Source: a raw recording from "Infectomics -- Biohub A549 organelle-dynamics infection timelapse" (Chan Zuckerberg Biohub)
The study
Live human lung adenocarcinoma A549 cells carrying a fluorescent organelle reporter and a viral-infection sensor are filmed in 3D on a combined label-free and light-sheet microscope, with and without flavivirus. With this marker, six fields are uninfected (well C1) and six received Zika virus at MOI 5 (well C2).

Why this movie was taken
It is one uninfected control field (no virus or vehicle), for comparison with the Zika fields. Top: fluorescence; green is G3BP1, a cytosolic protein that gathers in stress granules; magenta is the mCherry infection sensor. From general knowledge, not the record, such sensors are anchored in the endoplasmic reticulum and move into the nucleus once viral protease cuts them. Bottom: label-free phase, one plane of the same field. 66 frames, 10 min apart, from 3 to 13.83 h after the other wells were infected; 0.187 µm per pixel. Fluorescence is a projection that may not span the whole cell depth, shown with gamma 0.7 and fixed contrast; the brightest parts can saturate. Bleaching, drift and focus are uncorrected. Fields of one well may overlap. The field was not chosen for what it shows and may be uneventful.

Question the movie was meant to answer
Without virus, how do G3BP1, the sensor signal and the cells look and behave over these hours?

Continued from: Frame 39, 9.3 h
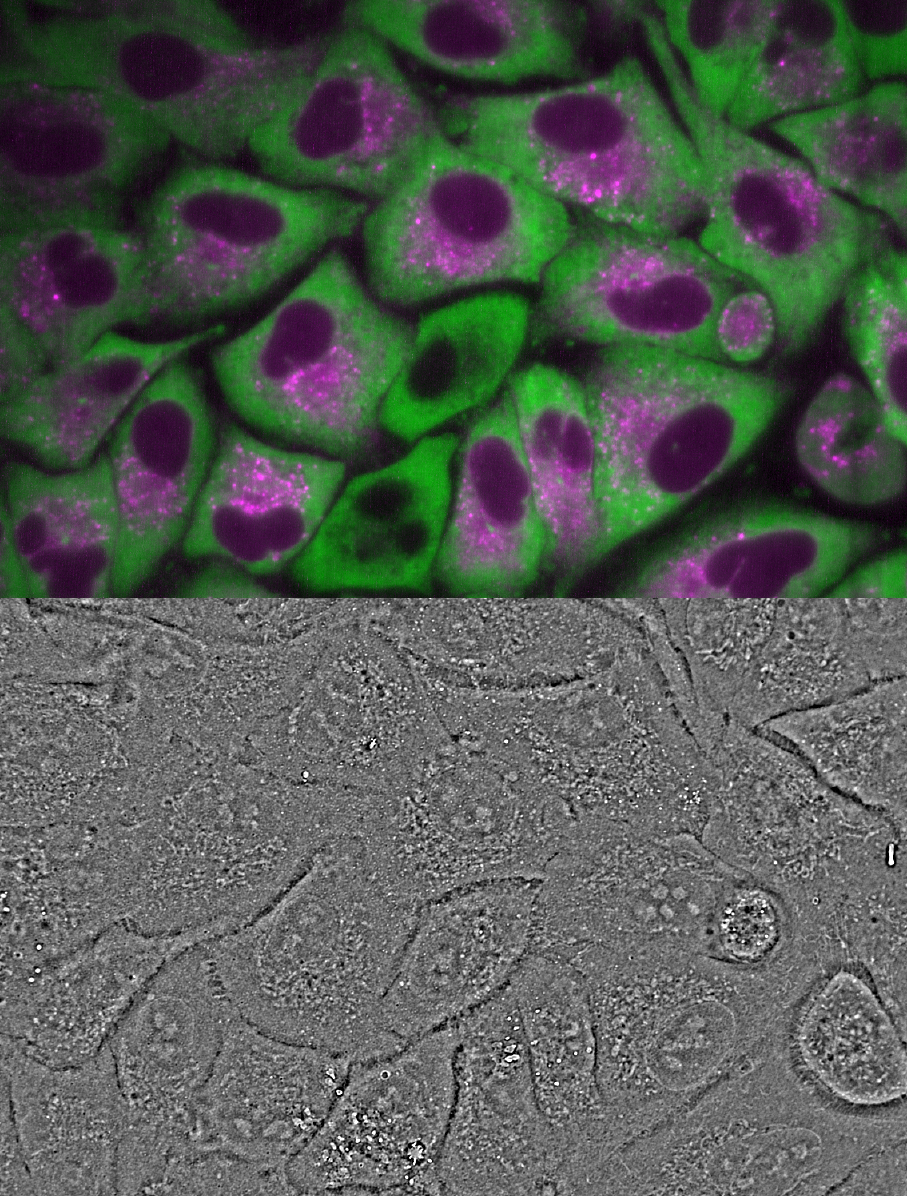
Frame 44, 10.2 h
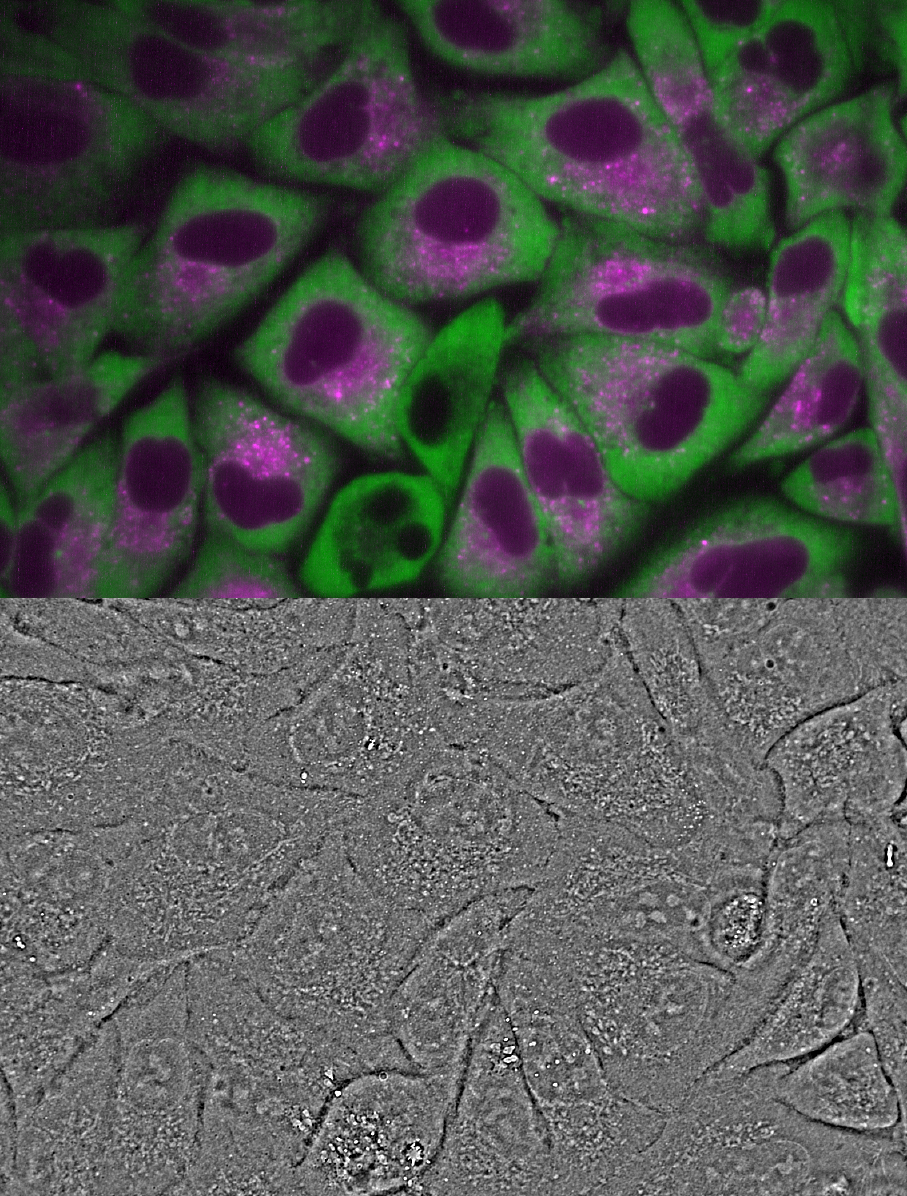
Two more divisions finish here, so the uninfected layer keeps adding cells with neither reporter switching on. The large rounded cell was indeed in mitosis: by 9.5 h it is two daughters, which flatten into triangles by 10.2 h. Its neighbour above has an intact nucleus at 9.3 h, is round with sensor puncta around its chromosomes at 9.5 h, and is two cells by 9.7 h. By 9.8 h their nuclei exclude G3BP1 again. As it rounds, the next cell toward the upper right edge pulls back, leaving fine retraction fibres across a small gap. The lower daughter spreads beside the small granular body, which narrows, probably from being squeezed.

In the narrow central daughter, the two nuclear lobes broaden into one notched nucleus, as in postmitotic smoothing.

The sensor-poor pair diverges. The upper cell becomes spindle-shaped, while the lower contracts and rounds around several G3BP1-free compartments. Two of these have been present since the first hour, unlike the brief loss of compartments in mitosis, so they are probably lobes of one nucleus, with vacuoles still possible. The speckle over this cell in phase does not move with it and says nothing about its health. Its brighter G3BP1 probably reflects thickness, since it forms no clear stress granules.

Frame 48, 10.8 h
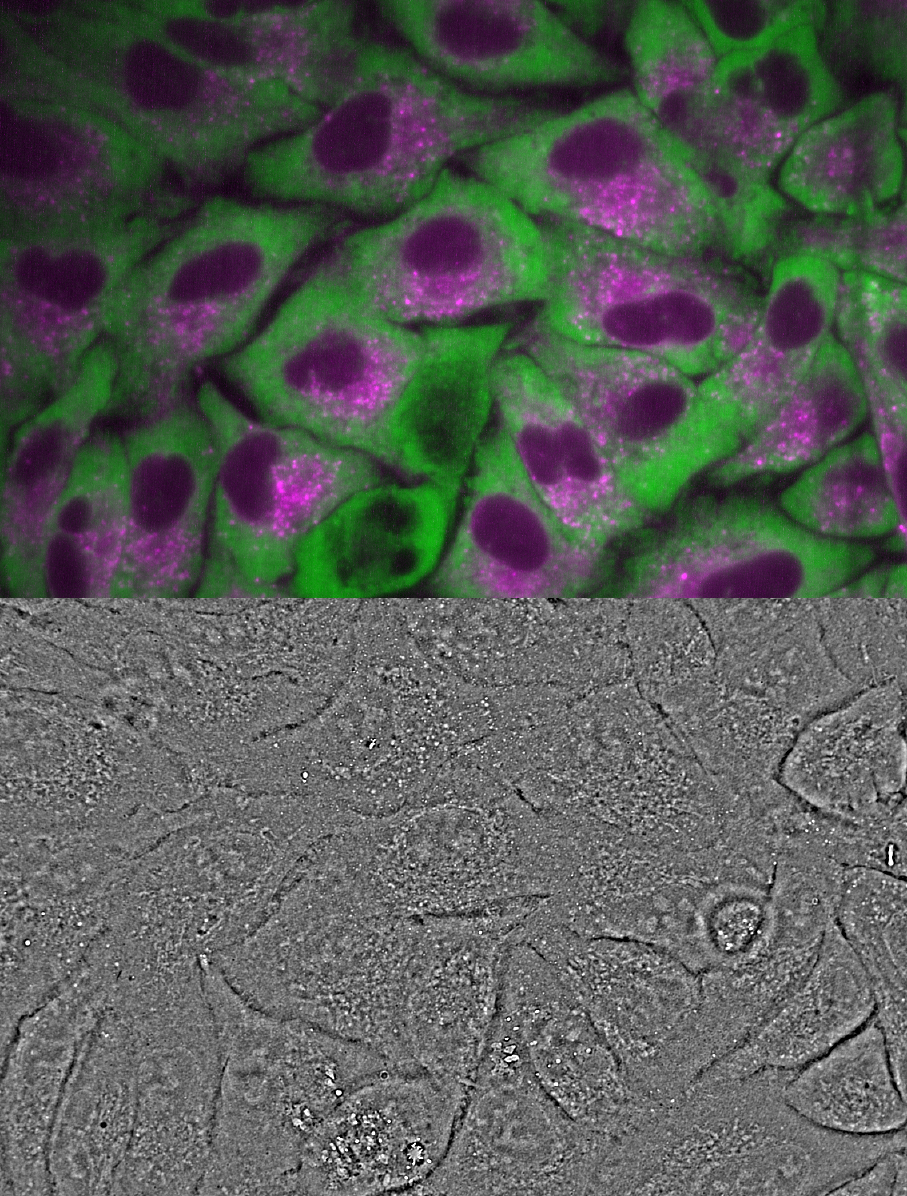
No new mitosis is evident, so most of the change in this crowding, uninfected layer is cells repositioning against one another. The upper sensor-poor cell broadens from a spindle into a polygon while its nucleus blurs and takes on G3BP1 haze. Phase still shows an oval nucleus at 10.5 h and the cell does not round, so cytoplasm or a neighbour probably overlaps it. Its lower partner keeps its G3BP1-free compartments and a smooth outline, with no sign of lysis. Near the upper right edge, the cell that had pulled back contracts into a compact polygon, with its sensor puncta gathered over the nucleus.

In the edge-cell daughter, nucleus and sensor cluster turn together again, but by about a quarter turn back in the opposite direction. This fits nucleus–centrosome coupling, with rotation that reverses rather than running one way. The narrow central daughter's nucleus deepens its cleft back into two lobes, which argues against steady postmitotic smoothing; squeezing or indentation by perinuclear organelles could maintain the cleft.

The small granular body becomes round and haloed in phase while its G3BP1 rim blurs and its sensor fades toward that of its surroundings. It keeps its place in the layer, so it is probably being covered by neighbours or lifted out of the fluorescence depth, though leakage of its contents is possible. G3BP1 stays dispersed, with no clear nuclear sensor gain.

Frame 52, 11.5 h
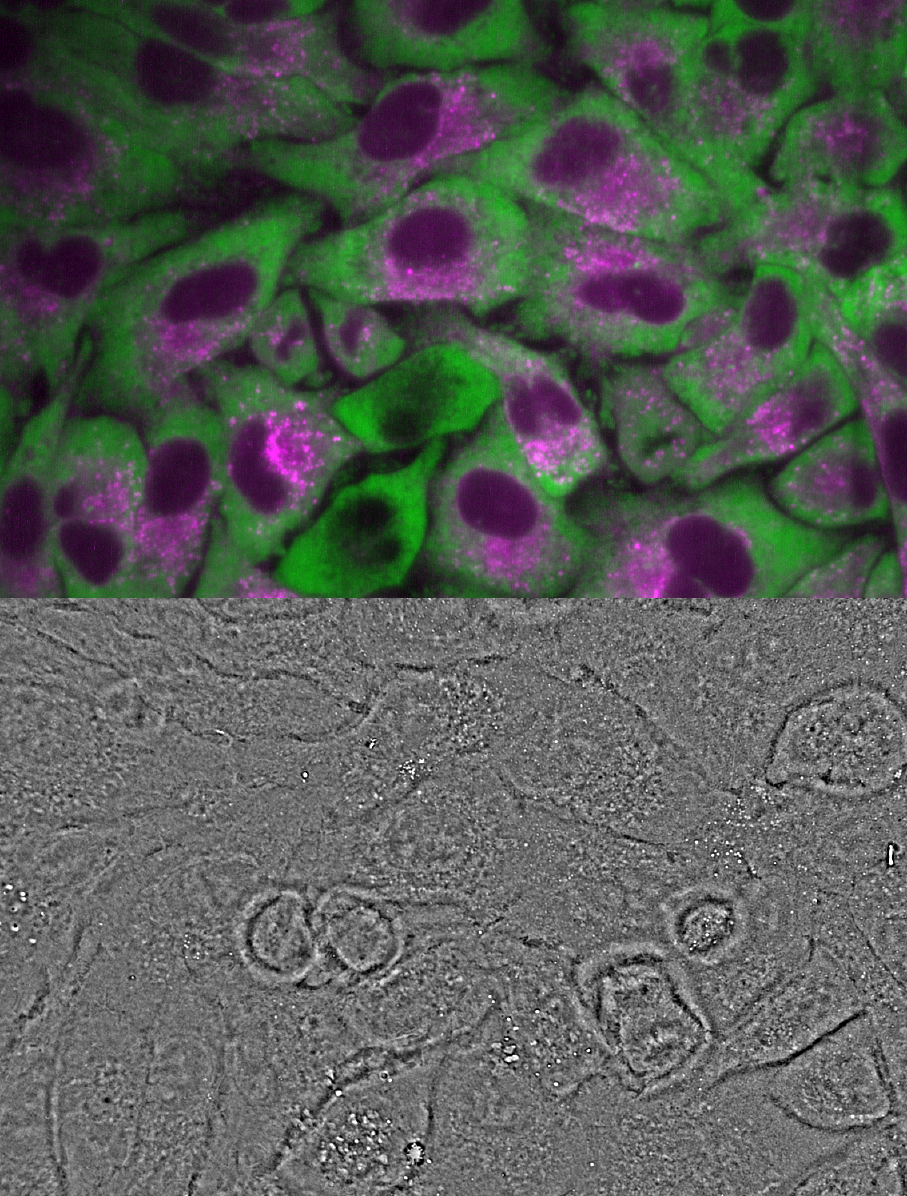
Two more uninfected cells have entered mitosis, and even in a crowded layer they round up and push their neighbours aside. Beside the upper sensor-poor cell, a flat cell's nucleus is smaller and rounder by 11.2 h, with sensor puncta drawn around it. By 11.3 h the cell is spherical, and G3BP1 and puncta surround a dark band, probably chromosomes. By 11.5 h phase resolves two daughters that have not yet spread. Next to the bilobed daughter, a second cell has an intact nucleus at 11.2 h and is rounding with G3BP1 inside the former nuclear space at 11.3 h. It remains undivided at 11.5 h, so mitotic timing may vary.

Near the upper right edge, the compact cell has become a smooth dome by 11.3 h without dividing. Its puncta still lie over its centre, so rounding alone does not prove mitosis here.

The lower sensor-poor cell elongates as its separate G3BP1-free compartments blur into one central area, making nuclear lobes or overlying cytoplasm more plausible than fixed vacuoles. Its smooth outline argues against lysis. The small granular body stays compact in phase, favouring coverage or a change of depth over rupture. G3BP1 stays diffuse, and interphase nuclei gain no clear sensor.

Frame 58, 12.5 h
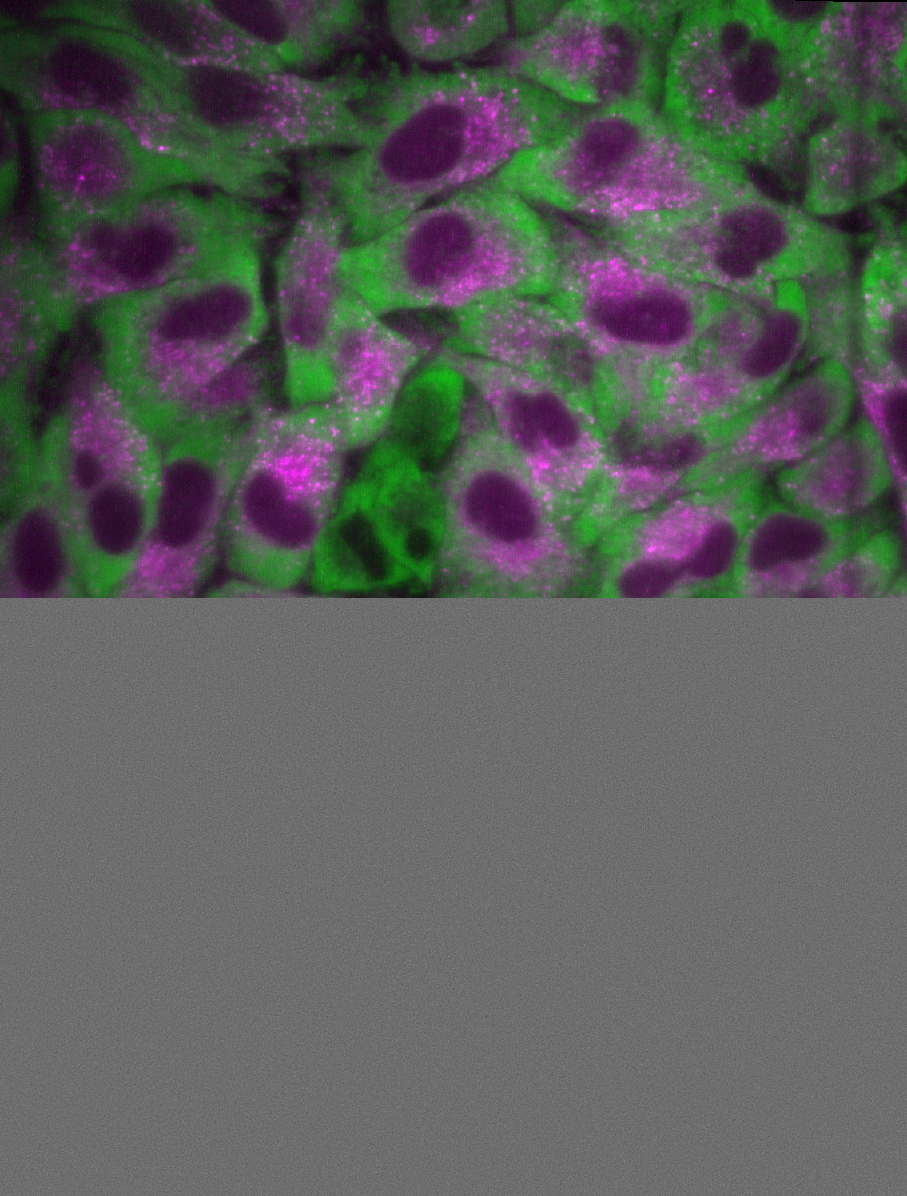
Mitosis dominates again, even in the sensor-poor cell that had earlier contracted. The lower sensor-poor cell rounds, and by 11.8 h G3BP1 has entered its nuclear space. By 12.0 h it is dividing in two, and by 12.2 h both daughters have G3BP1-excluding nuclei, so its earlier contraction was not a sign of dying.

The two mitotic cells from the last interval also finish. Beside the bilobed daughter, the slower cell has divided by 11.7 h, while the other pair, wedged between neighbours, is drawn into narrow shapes. The large cell at the lower edge goes from an intact nucleus at 11.5 h to rounding at 11.7 h and two daughters at 11.8 h. A cell at the far left rounds at 12.0 h, probably dividing too.

Two other cells round without resolving yet. The dome near the upper right edge stays rounded until at least 12.3 h with sensor over its centre, then shrinks by 12.5 h with no distinct nucleus. The upper sensor-poor cell contracts and its nucleus blurs. Early mitosis, detachment or overlap by neighbours are all possible. Sensor overlies some new nuclei, but its punctate look favours crowded perinuclear organelles over cleavage. No convincing stress granules form.

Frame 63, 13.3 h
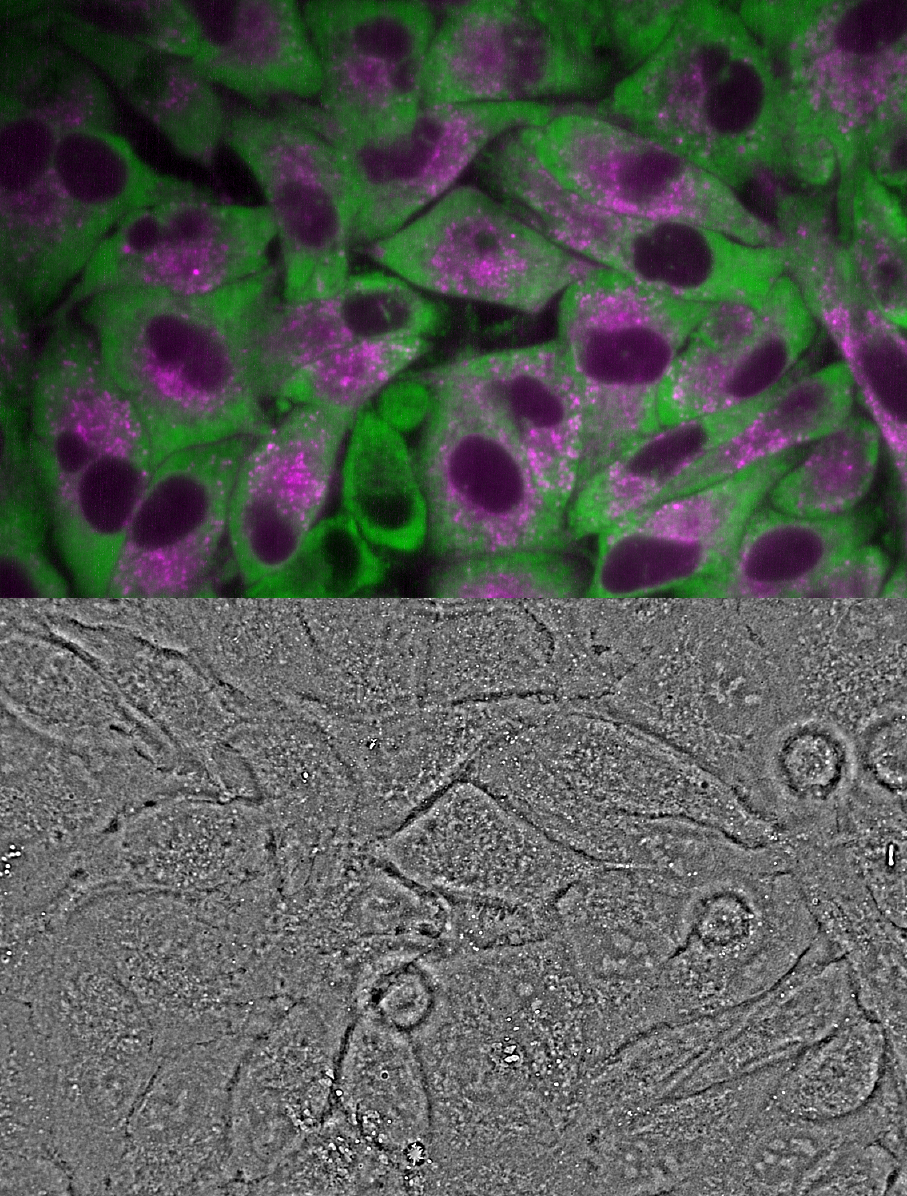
For the first time, a cell followed inside this uninfected layer shrinks away instead of visibly dividing. The upper sensor-poor cell narrows, lifts into a haloed sphere about 16 µm wide with no clear nucleus by 13.0 h, then shrinks to a single body about 9 µm wide by 13.2 h, roughly a fifth of the volume. No daughters appear, so apoptotic shrinkage or extrusion is more likely than early mitosis, although part of it may lie outside the imaged depth.

The domed cell near the upper right edge behaves differently. It lifts into a sphere about 16 µm wide at 12.7 h, and at 12.8 h two spheres lie there, the complete one about 12 µm wide and holding roughly 40% of the earlier volume. That fits division, although the second is cut by the field edge. Both stay round to 13.3 h, only faintly visible in fluorescence, whereas earlier daughters spread within about 20 min, so these are probably poorly attached or dying.

Beside the shrinking cell, one whose nucleus is crossed by a thin G3BP1 line, probably a nuclear-envelope fold, retracts by roughly 25 µm. This reopens a gap crossed by fine retraction fibres, so closure is reversible.

The polygonal neighbour above has an intact nucleus at 13.2 h. By 13.3 h G3BP1 and puncta crowd its centre, leaving a small dark patch, so it is probably entering mitosis. The lower sensor-poor daughters keep G3BP1-excluding nuclei. G3BP1 remains dispersed, and interphase nuclei show no clear sensor gain.

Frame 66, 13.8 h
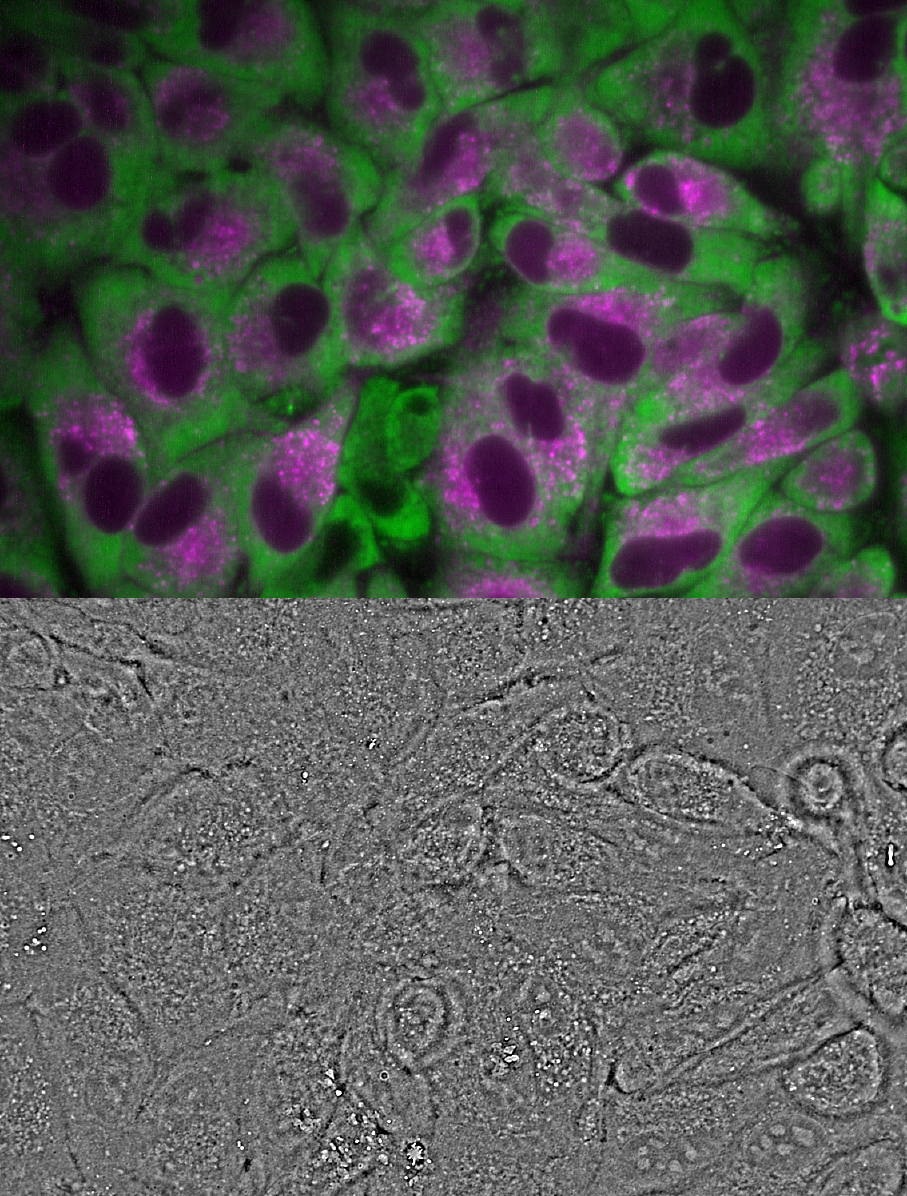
The uninfected layer ends this recording still proliferating. The polygonal cell was indeed entering mitosis: it blebs at 13.5 h and is two daughters with G3BP1-excluding nuclei by 13.7 h. The long cell above rounds around a dark plate, probably metaphase chromosomes, at 13.5 h and has divided by 13.7 h. Its right daughter gathers sensor puncta beside the new nucleus, while its left daughter's nucleus is hazed by sensor, probably from overlying organelles. A blebbing cell at the far upper left yields two probable daughters. At the right edge, a cell with an intact nucleus at 13.7 h has rounded by 13.8 h, with coarse puncta filling the former nuclear area, probably new mitosis.

Spreading cells largely refill the reopened gap. The shrunken sensor-poor body now lies inside a second G3BP1-rich outline, suggesting engulfment by its neighbour, although overlap is possible. The small spheres near the upper right edge have not spread an hour after appearing; the complete one is still only about 10 µm wide. If they are daughters, they have failed to reattach. The old granular body flattens between neighbouring nuclei but is still present.

Over nearly 11 h, growth, migration and occasional loss produced no convincing stress granules or clear interphase nuclear sensor gain, but mitosis and organelle overlap repeatedly mimicked nuclear entry.

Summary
These uninfected A549 cells closed a gap by migrating and dividing, while G3BP1 stayed dispersed in the cytosol. At 3.0 h flat cells bordered a large gap. By 6.3 h lamella extension and rear retraction had carried cells well into it, one nucleus travelling nearly 40 µm in an hour; the last space closed by 8.7 h.

More than a dozen divisions followed one course: cells rounded, G3BP1 entered the nuclear space, presumably as the envelope opened, and daughters excluded it again, often within 10–30 min of rounding. Divisions were seen at 3.7, 7.2–8.5, 9.3–9.7, 11.3–12.2 and 13.5–13.8 h. Sensor puncta were partitioned between daughters, often gathering beside their new nuclei. Crowded cells still rounded to divide, as at 11.5 h.

Loss was rare. A sensor-rich body that indented its host's nucleus at 3.0 h lay outside that host by 6.0 h, blebbed at 7.8 h, and persisted in the layer to the end, smaller and dim in fluorescence. It was probably a dying cell released from a cell-in-cell structure: a crescent host nucleus is typical of entosis, and inner cells can escape (PMC7563411). A sensor-poor cell shrank by 13.2 h, and a neighbour may have engulfed it. Near the upper right edge, a cell rounded for over an hour and became two small spheres at 12.8 h, probably daughters, which never spread.

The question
Without virus, G3BP1 stays diffuse and outside interphase nuclei, with only occasional tiny points and no convincing stress granules. The sensor stays mainly in perinuclear puncta, with faint, even nuclear signal from the start. Cells migrate, divide and crowd. The frames at 3.0, 6.3, 9.3 and 13.8 h show this. Mitosis mimics nuclear entry at 9.3 and 11.5 h, and the sensor-rich body, reaching about five times its surroundings, mimics a positive nucleus at 7.8–8.3 h.

The movie answers the question clearly for appearance and behaviour in this field, but only partly for the reporters. A screen for sensor-filled nuclei found none that could not be put down to mitosis, overlap or that body, whereas the same screen picked out sensor-filled nuclei in one Zika field by 7–9 h, so the sensor can respond. The sensor channel's background steps at 5.3, 8.3 and 13.3 h, and uncorrected bleaching, prevent reading slow intensity trends. Stress-granule formation is not tested. One field cannot establish well-wide rates or any full difference from Zika.

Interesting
1. Two adjacent cells lack visible sensor puncta but contain bright G3BP1, and the daughters of one remain sensor-poor. This could be heritable loss or silencing of the sensor, making such cells blind to infection. I am fairly confident of the phenotype, not the cause. Sorting, clonal growth and transgene PCR would test it; following many such cells would show whether the one loss was chance.

2. The sensor looks punctate, unlike a plain ER network, and puncta move with the nucleus and gather at the poles in mitosis. Lysosomal delivery would explain this, since mCherry freed by lysosomal proteolysis still fluoresces there (PMC3931630), and could reduce the sensor available for cleavage. Confidence is moderate; LAMP1 co-imaging, ER labelling and bafilomycin would test it.

3. Mitosis is fast. The first cell went from an intact nucleus to two rebuilt ones in 20 min, against a mean mitotic duration near 30 min in other A549 cells (PMC3180452). Variation between lines could explain this, as could an error in the nominal frame interval, which would rescale every speed here. Confidence is low; checking acquisition timestamps would settle it.

4. Postmitotic nuclei lobe around organelle clusters, and one narrow daughter's cleft broadened, then deepened. Crowding or perinuclear organelles may sustain it. I am confident of the shape, unsure of the cause. Lamin and centrosome imaging, with varied density or nocodazole after mitosis, would separate these.

